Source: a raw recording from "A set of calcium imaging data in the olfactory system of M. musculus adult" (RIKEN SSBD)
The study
In vivo two-photon GCaMP imaging of olfactory sensory neurons, their axon terminals in glomeruli, and mitral/tufted cells. Activity is compared during nasal airflow (natural breathing, artificial sniffing or continuous flow) and during odors at several dilutions.

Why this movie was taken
It is one trial of a concentration series in a tracheotomized mouse, with octylamine, 'Pna' (probably phenethylamine) and blank trials. Here the odor is 'Pna' 1:300, inferred from the file label. GCaMP3 (brighter when calcium rises) is in mitral/tufted cells, inferred to be dendrites in glomeruli. Artificial sniffing is inferred at one cycle per 0.6 s; odor times are unknown. Both panels show the same 509 x 24 µm strip (0.66 µm per pixel). Top: fluorescence, gray, lightly smoothed. Bottom: dF/F against the mean of 37-42 s, 4 µm blur: black no change, red +30%, yellow +80%, white +150% or more, blue -25%, cyan -50%. 377 frames, 0.106 s apart, each the mean of 3 scans, cover 37.0-76.9 s of a 77 s recording. There is no motion or bleaching correction and detector offset is not subtracted, so drift or focus shifts can mimic signal.

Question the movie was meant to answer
Does mitral/tufted fluorescence change during this trial, where along the strip, when, and is any change tied to the sniff cycle?

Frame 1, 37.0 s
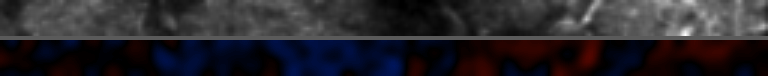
Mitral and tufted cells, the olfactory bulb's output neurons, are being filmed here through what are probably their apical dendritic tufts inside glomeruli. Each glomerulus collects axons from sensory neurons sharing one odorant receptor. Those axons release glutamate onto the tufts, while periglomerular and short-axon cells shape and inhibit the response. Depolarization and spikes that spread back into the tuft let calcium in, and GCaMP3 brightens, lagging and smoothing the electrical events. Because the trachea is cut, nasal airflow is set by the experimenter, so sniff-driven input (one cycle per 0.6 s, about six frames) can be separated from breathing. The trial asks which glomeruli the dilute amine odor recruits or suppresses.

The strip crosses several patches of fine-textured neuropil, probably separate glomeruli, divided by dim gaps that may be vessels or unlabelled periglomerular tissue. Near one end a bright, slanting process, perhaps a dendrite, borders the brightest neuropil. The tufts appear to be at rest: the middle patches sit slightly below their early mean and those toward the bright end slightly above, with no strong focal calcium rise. This mild regional split could reflect different sniff phases, ongoing activity or slight tissue movement; one frame cannot tell.

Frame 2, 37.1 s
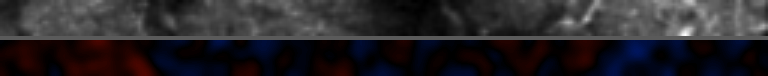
The mitral and tufted tufts are probably already being driven by the sniff, with each territory at its own point in the cycle. Within 0.1 s the middle patches climbed from about 5% below their early mean back to that mean. The brightest neuropil beyond the slanting process slid from about 2% above its mean to 2% below, and the patches at the opposite end rose about 3%. Averaged over a whole territory, frame noise is only 1-2%, so at least the middle's step is more than flicker.

Opposite moves in neighbouring glomeruli suit input that arrives at different times after air enters the nose. The dimming needs no tissue movement: purified GCaMP3 at body temperature loses its calcium signal with a half-time near 0.13 s [PMC4630588], so a fall of a few percent can occur within one frame. Nor is odor needed, since in the blank trial of this series the same territories swing every 0.6 s. Slight tissue displacement cannot be excluded yet, and two frames cover too little of a cycle to test coupling. No glomerulus stands out as recruited by odor.

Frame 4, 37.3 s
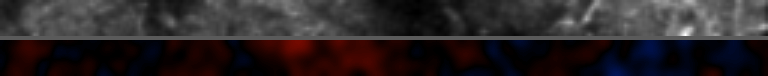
Mitral and tufted tufts in the middle neuropil are probably taking up a little calcium on a sniff. A stretch about 90 µm wide, roughly the width of a mouse glomerulus, went from near its early mean to about 8% above it within 0.1 s and stayed near 7% in the next frame. A shared burst of glutamate from sensory axons responding to the incoming air could do this, since GCaMP3 can start to rise that fast.

The patches at the opposite end peaked slightly earlier, about 4% up, and are already falling, while the brightest neuropil beyond the slanting process stays 2-3% below its mean. The far end leading and the middle following looks more like a difference in sniff phase than a single tissue shift, which would tend to move all the territories at once. Some movement could still contribute, since the middle rise reaches the edge of the dim gap, where small shifts weigh more in dF/F.

About half a sniff cycle has passed, so a trough in the middle near 37.6 s, one cycle after the low first frame, would be the test for coupling.

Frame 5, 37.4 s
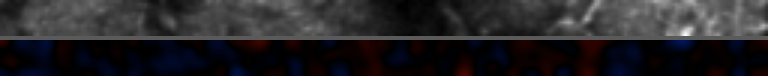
The mitral and tufted tufts in the middle neuropil are back at their early mean, so calcium is probably falling after the small sniff-timed rise. The mean fluorescence of the territory went from 7% above to about zero in one 0.1 s step. That is brisk, but the sensor's release half-time is near 0.13 s at body temperature in vitro [PMC4630588], and the step is several times the 1-2% frame noise. A small real calcium pulse remains the more likely cause.

Beyond the slanting process, the brightest neuropil recovers slightly from its shallow dip as the middle falls, and the far-end patches, which rose first, are now a little below their mean. Each territory is therefore moving in its own phase. Glomeruli whose sensory axons fire at different moments of the airflow cycle would do this. A see-saw tilt of the tissue with heartbeat or breathing could look similar, and a full sniff cycle has not yet passed. No glomerulus shows a lasting change.

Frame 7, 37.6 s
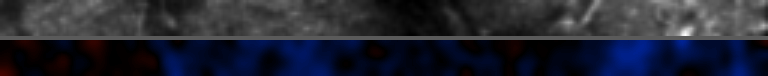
The middle mitral and tufted tufts have reached the trough of their cycle, one sniff period after the first frame. They sank about 4% and then 6% below their early mean, matching the 5% dip at 37.0 s, with one peak between. This is the repeat that sniff coupling predicts, although one cycle is thin evidence. Between bouts of sensory input, calcium pumped out of the tuft and released from GCaMP3 would give such a graded fall.

The bright neuropil beyond the slanting process fell in two steps to about 7% below its mean. It was slightly above its mean at 37.0 s, so it does not repeat the first frame; a different phase and a cycle-to-cycle change in drive could both contribute. The far-end patches dipped about 3% and are already recovering, again ahead of the middle. A focus shift is less likely than it would be if all territories dimmed together, but it is not excluded. The landmarks show no obvious sideways movement, and no glomerulus is excited by odor.

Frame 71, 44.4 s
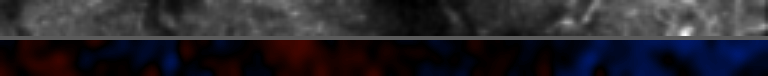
The mitral and tufted tufts have been following the sniff for the whole interval. The middle neuropil peaks at 43.9 and again at 44.4 s, after about a dozen evenly spaced cycles of 0.6 s since 37.2 s, with a trough about 7% below its mean between these last two peaks. A rhythm this regular, at the period set by the experimenter's airflow, is much better explained by sniff-timed glutamate release than by noise.

The territories keep their own phases. The bright end beyond the slanting process peaks about 0.1-0.2 s after the middle, as at 44.0 s, while the far end runs about 0.1 s ahead of it. The dim neuropil between the gap and the slanting process shows no rhythm, so a shared brightness change is not the source. Tilting of the tissue at the airflow rhythm is not ruled out, but sideways movement of the landmarks at this period is only about 0.1 µm.

The bright neuropil is now about 5% below its early mean but was slightly above it 0.4 s ago, so this is its sniff trough and not sustained inhibition. No glomerulus holds a raised or lowered calcium level, and odor is not required for this cycling: the blank trial of this series shows it too.

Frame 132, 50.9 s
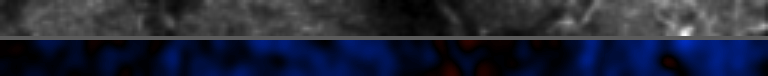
The mitral and tufted tufts are still cycling with each sniff, in a fixed order: the middle neuropil rises first and the bright end follows about 0.1-0.2 s later. In the latest cycle the middle went from about 7% below its early mean at 50.2 s to about 4% above at 50.5 s, as the bright end was still climbing toward its own mean at 50.6 s. By 50.8-50.9 s both were low again, completing one more of the 0.6 s cycles that have run unbroken through this interval.

Airflow alone probably drives this. The blank trial of this series shows the same rhythm and the same order, and in other work about half of all glomeruli receive airflow-driven sensory input without odor [PMC13116878]. Different latencies of receptor-specific input, or different local circuits, could set the fixed lag. The fall within 0.1-0.2 s is compatible with GCaMP3 at body temperature [PMC4630588]. Small tissue movement with each airflow pulse may add to the swings.

Averaged over the cycle, the middle and bright end sit about 5-7% below their early means. The blank shows a similar sag, so bleaching, drift or adaptation to airflow is likelier than odor inhibition. No glomerulus shows sustained excitation.

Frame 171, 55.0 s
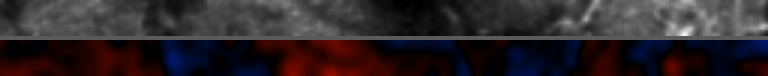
Mitral and tufted tufts in part of the middle neuropil have probably just taken up calcium, in the strongest candidate response so far. Within 0.1 s, a stretch about 80 µm wide, roughly one glomerulus, went from about 10% below its early mean to about 10% above. The far-end patch rose less, from about 6% below to 4% above, up to the dim gap bordering it, while the neuropil between the two stayed near or below its mean. Shared glutamate release onto the tufts of particular glomeruli would give such selectivity, and the landmarks stay in place.

In the sniff cycle before, the middle only climbed back toward its mean around 54.6-54.7 s and sank again, so this rise already exceeds the rhythm. It starts when the next sniff peak is due, as expected if the sniff is carrying something new into the nose. It could mark odor arrival: odor timing is unknown, but the blank trial of this series shows no such rise in the middle at this time. The bright end climbed only back to its mean in this step, so the middle is again ahead. A further climb followed by slow decay, or stronger peaks each sniff, would support an odor response.

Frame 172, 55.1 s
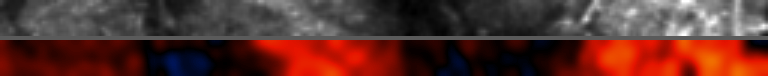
Mitral and tufted tufts in at least two glomerular territories are now taking up calcium together, and this is the first clear response of the trial. The middle neuropil climbed again, from about 10% to nearly 30% above its early mean. In the same 0.1 s the bright neuropil beyond the slanting process jumped from its mean to about 35% above, and over 40% in places.

Both rises exceed the earlier sniff-sized swings of about 12% in the middle and 8% at the bright end. The landmarks hold position, while the dim gap and the patch between the far end and middle stay near their means. That selectivity, and a second step upward instead of a drop, make tissue tilt unlikely as the main cause.

Odor-driven glutamate from sensory axons is the probable drive. The rise comes when the next sniff peak is due, so the odor probably arrives with that sniff. The far end, at about 10%, is weakly recruited at most. The bright end's main rise came about 0.1 s after the middle's, the same order the two territories kept in the airflow rhythm before odor.

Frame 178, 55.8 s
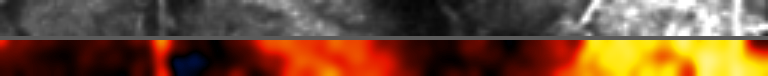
The responding mitral and tufted tufts now hold calcium and are topping it up with a second sniff. Beyond the slanting process, the bright neuropil rose to about 75% above its early mean by 55.3 s, eased to about 60% by 55.5 s, then reached about 85% by 55.8 s, with its brightest parts near 100%. The middle peaked just over 40% at 55.2 s, slipped to about 20-25% by 55.5 s and regained nearly 40%. The roughly 0.6 s spacing fits the inferred sniff, which had the same period before odor, and the first peak again came in the middle first. The bright end's proportionally smaller dip suggests glutamate drive outlasting each sniff, or calcium clearing too slowly between them.

A thin process in the gap near the far end also brightened from 55.2 s, a little later than the middle, probably a dendrite of another responsive cell. Neuropil outside the slanting process climbed even during the bright end's dip, so scattered light alone is unlikely.

The far end's earlier rise faded and partly returned, a swing little larger than its resting sniff rhythm, so recruitment there is weak at best. The slight dip beside the thin process could be inhibition or a focus shift.

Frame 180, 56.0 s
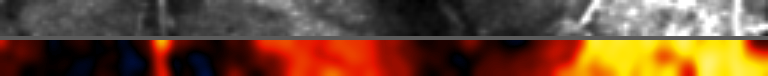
The mitral and tufted tufts beyond the slanting process are holding their calcium at about 80-90% above the early mean, while the middle tufts are past their second sniff peak. The middle reached about 42% at 55.9 s and then eased to about 33%, and the bright end turned down from its own maximum near 88% in the same step. A fall of this size in 0.1 s is well above frame noise and fits GCaMP3 clearing between sniffs.

The thin process near the far end stays bright, at one end nearly 60%. It stands out from flanking neuropil near its mean, which supports calcium in a separate responsive dendrite.

The far-end tufts slipped from about 5% above their mean to around it, the size of their usual sniff swing, so this is not evidence of inhibition. The dip beside the thin process has broken up and similar specks appear on its other side, so noise or focus now looks likelier than local inhibition.

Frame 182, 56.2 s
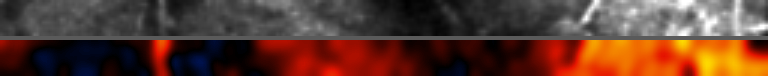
The responding mitral and tufted tufts are in the trough between two sniffs, as clearance outpaces glutamate-driven calcium entry. The middle tufts fell in two steps, from about 33% to just under 20% above their early mean, while the bright neuropil beyond the slanting process eased from about 80% to 50%. The thin process near the far end dimmed slightly, by much less than either. A near-halving within 0.2 s is compatible with GCaMP3, whose release half-time is near 0.13 s at body temperature in vitro [PMC4630588], so no focus shift or active inhibition is needed.

The middle's trough is nearly as deep as the one at 55.5 s and comes about 0.6 s after it, so its response is cycling with the sniff and not yet waning. The bright end's trough is lower than its previous one of about 60%, so some decline may be starting there, through receptor adaptation or inhibition.

Neuropil on both sides of the thin process has sunk a few percent, no more than its usual sniff swing, so surround inhibition need not be invoked.

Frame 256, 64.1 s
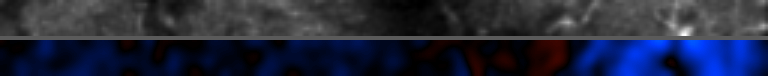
The odor response has run its course over the last eight seconds, differently in each cell group. The middle tufts kept following every sniff, peaking at about 32-40% until 60.6 s and then fading over about 2 s. The bright tufts beyond the slanting process faded early despite continued input elsewhere: their peaks fell from 65% at 56.4 s to about 30% by 57.7 s, rode the sniff near 25-30%, and dropped through their mean at about 61.2-61.4 s. The thin process climbed slowly to about 65% near 58.1 s and is now back at baseline. Receptor adaptation and local inhibition could both shorten the bright end's response.

The bright end now sits about 16% below its early mean, and its sniff swings have shrunk to 2-3%. In the blank trial of this series it keeps large swings at this time, so the loss of drive is probably an aftereffect of odor, although bleaching or drift adds to the dimming. Adapted sensory input may explain it better than lateral inhibition: in other work, suppressed mitral and tufted calcium nearly always came with suppressed glutamate [PMC8059884].

The middle tufts still swing with the sniff, reaching about 11% at 63.6 s and dipping below their mean at 64.0 s, so airflow continues to reach the nose.

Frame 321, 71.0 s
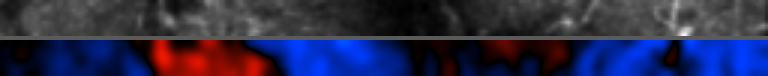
The sniff rhythm has just stopped, and the mitral and tufted tufts are redistributing their activity. The middle tufts kept cycling every 0.6 s until a last peak near 69.6 s, then slid to about 20% below their early mean by 70.6 s and stayed flat. The blank trial of this series shows the same stop and the same fall near 70 s, so the cause is probably a change in airflow, either sniffing switched off or continuous flow, and not odor. Losing rhythmic mechanical input would lower calcium in tufts it had been driving.

The territory just past the thin process near the far end, about 70 µm wide and near its mean during the odor response, does the opposite: it stepped to about 10% above its mean at 70.4 s and is near 20%, with its brightest spots at 40%. Its sharp border with the falling middle probably separates two glomeruli. Release from inhibition, or sensory neurons that respond to the new airflow, could explain the rise. The landmarks hold position to within about 1 µm, and opposite changes on either side of the border are hard to get from a simple focus shift.

The bright end has stayed about 10-17% below its mean since 64 s, with only small sniff swings, so its loss of drive has lasted many seconds.

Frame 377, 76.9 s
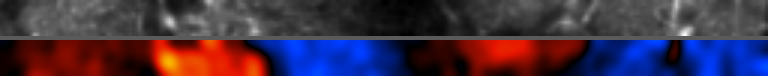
No mitral or tufted territory is following a sniff any more. The middle tufts, which cycled at every sniff until about 70 s, have stayed flat at about 20% below their early mean, and the bright end is steady about 15-18% down. Both fit tufts that have lost rhythmic airflow input.

Other tufts have gained calcium slowly instead. The territory past the thin process rose to about 40% by 74-75 s and has eased to about 30%, with a small process beside it peaking near 80%. The dim neuropil between the broad gap and the slanting process climbed to about 15-20%, and the far-end tufts went from below their mean to about 12% above. These signals waver irregularly, without the 0.6 s beat. Seconds-long ramps suggest ongoing bulb activity, disinhibition or a response to altered airflow.

The blank trial of this series shows the same pattern of losers and gainers, with a weaker rise past the thin process, so the switch itself does not need odor, although earlier odor may change its strength. The small bright features were already visible, dimmer, in the first frames, so they are probably the same structures brightening. Slow focus drift may contribute. The clearest odor-like response remains the one that began at 55 s.

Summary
Mitral and tufted cells receive glutamate from sensory axons in glomeruli, while periglomerular and short-axon cells inhibit the circuit; GCaMP3 reports the resulting calcium in their tufts. From 37 to 55 s the tufts followed the sniff without odor: the middle neuropil swung by about 12% and the bright end by about 8% every 0.6 s. At 55.0-55.1 s the middle tufts brightened, followed by those beyond the slanting process, which averaged up to about 88% above their early mean at 55.9 s.

A thin process, probably a dendrite, joined them and peaked near 58 s. The middle kept peaking at 32-40% on every sniff until 60.6 s. The bright end faded to about 30% by 57.7 s and fell below its mean after 61.2 s, staying about 10-18% down. Near 70 s the sniff rhythm stopped everywhere. The middle then fell to about 20% below its mean, while the territory past the thin process rose to about 40% by 75 s and ended near 30%.

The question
Yes, fluorescence changes, and it is tied to the sniff cycle. The response from 55 to about 62 s is strong in the middle, the bright end and the thin process, while the patch between the thin process and the middle stays near its mean. The blank trial of this series shows no such rise, so odor is the probable cause, with timing inferred from the response.

Sniff coupling holds for 55 middle peaks from 37 to 70 s. The period is 0.60 s, the same as in the blank, so airflow alone can drive it; about half of glomeruli receive airflow-driven input in other work [PMC13116878]. During odor the middle's swings nearly double. The neuropil between the dim gap and the slanting process shows no rhythm before odor, and the landmarks move sideways by only about 0.1 µm per cycle, so movement is unlikely to be the main source, although axial movement was not measured. The changes after 70 s also occur in the blank, so they probably reflect changed airflow and not this odor.

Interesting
1. The territories keep different sniff phases: before odor the far end leads the middle by about 0.1 s, and the bright end lags it by about 0.13 s, as in the blank. During odor the bright end's lag shrinks to about 0.05 s. Receptor-specific timing or local inhibition could set this. Confidence is high for the lag and moderate for the shift, at 0.1 s sampling. Test: faster scans aligned to a recorded sniff trigger.

2. The bright end fades while the middle keeps responding, then stays low with sniff swings of about 3%, against about 8% before odor and 10% in the blank. It faded soonest at 1:100 and lasted best at 1:2700, which suggests adaptation or inhibition that grows with concentration. Confidence is moderate, with one trial per dilution. Test: image sensory-axon or glutamate signals in the same glomeruli.

3. When the rhythm stops, the middle and bright tufts dim and the territory past the thin process brightens. That rise is larger after stronger 'Pna' (about 65% at 1:100, 36% at 1:300, 18% at 1:2700, 6% in the blank), so earlier odor may prime it; the octylamine trial's rise began before the stop, so other causes exist. Confidence is low to moderate. Test: repeat trials with logged airflow and volumetric imaging.

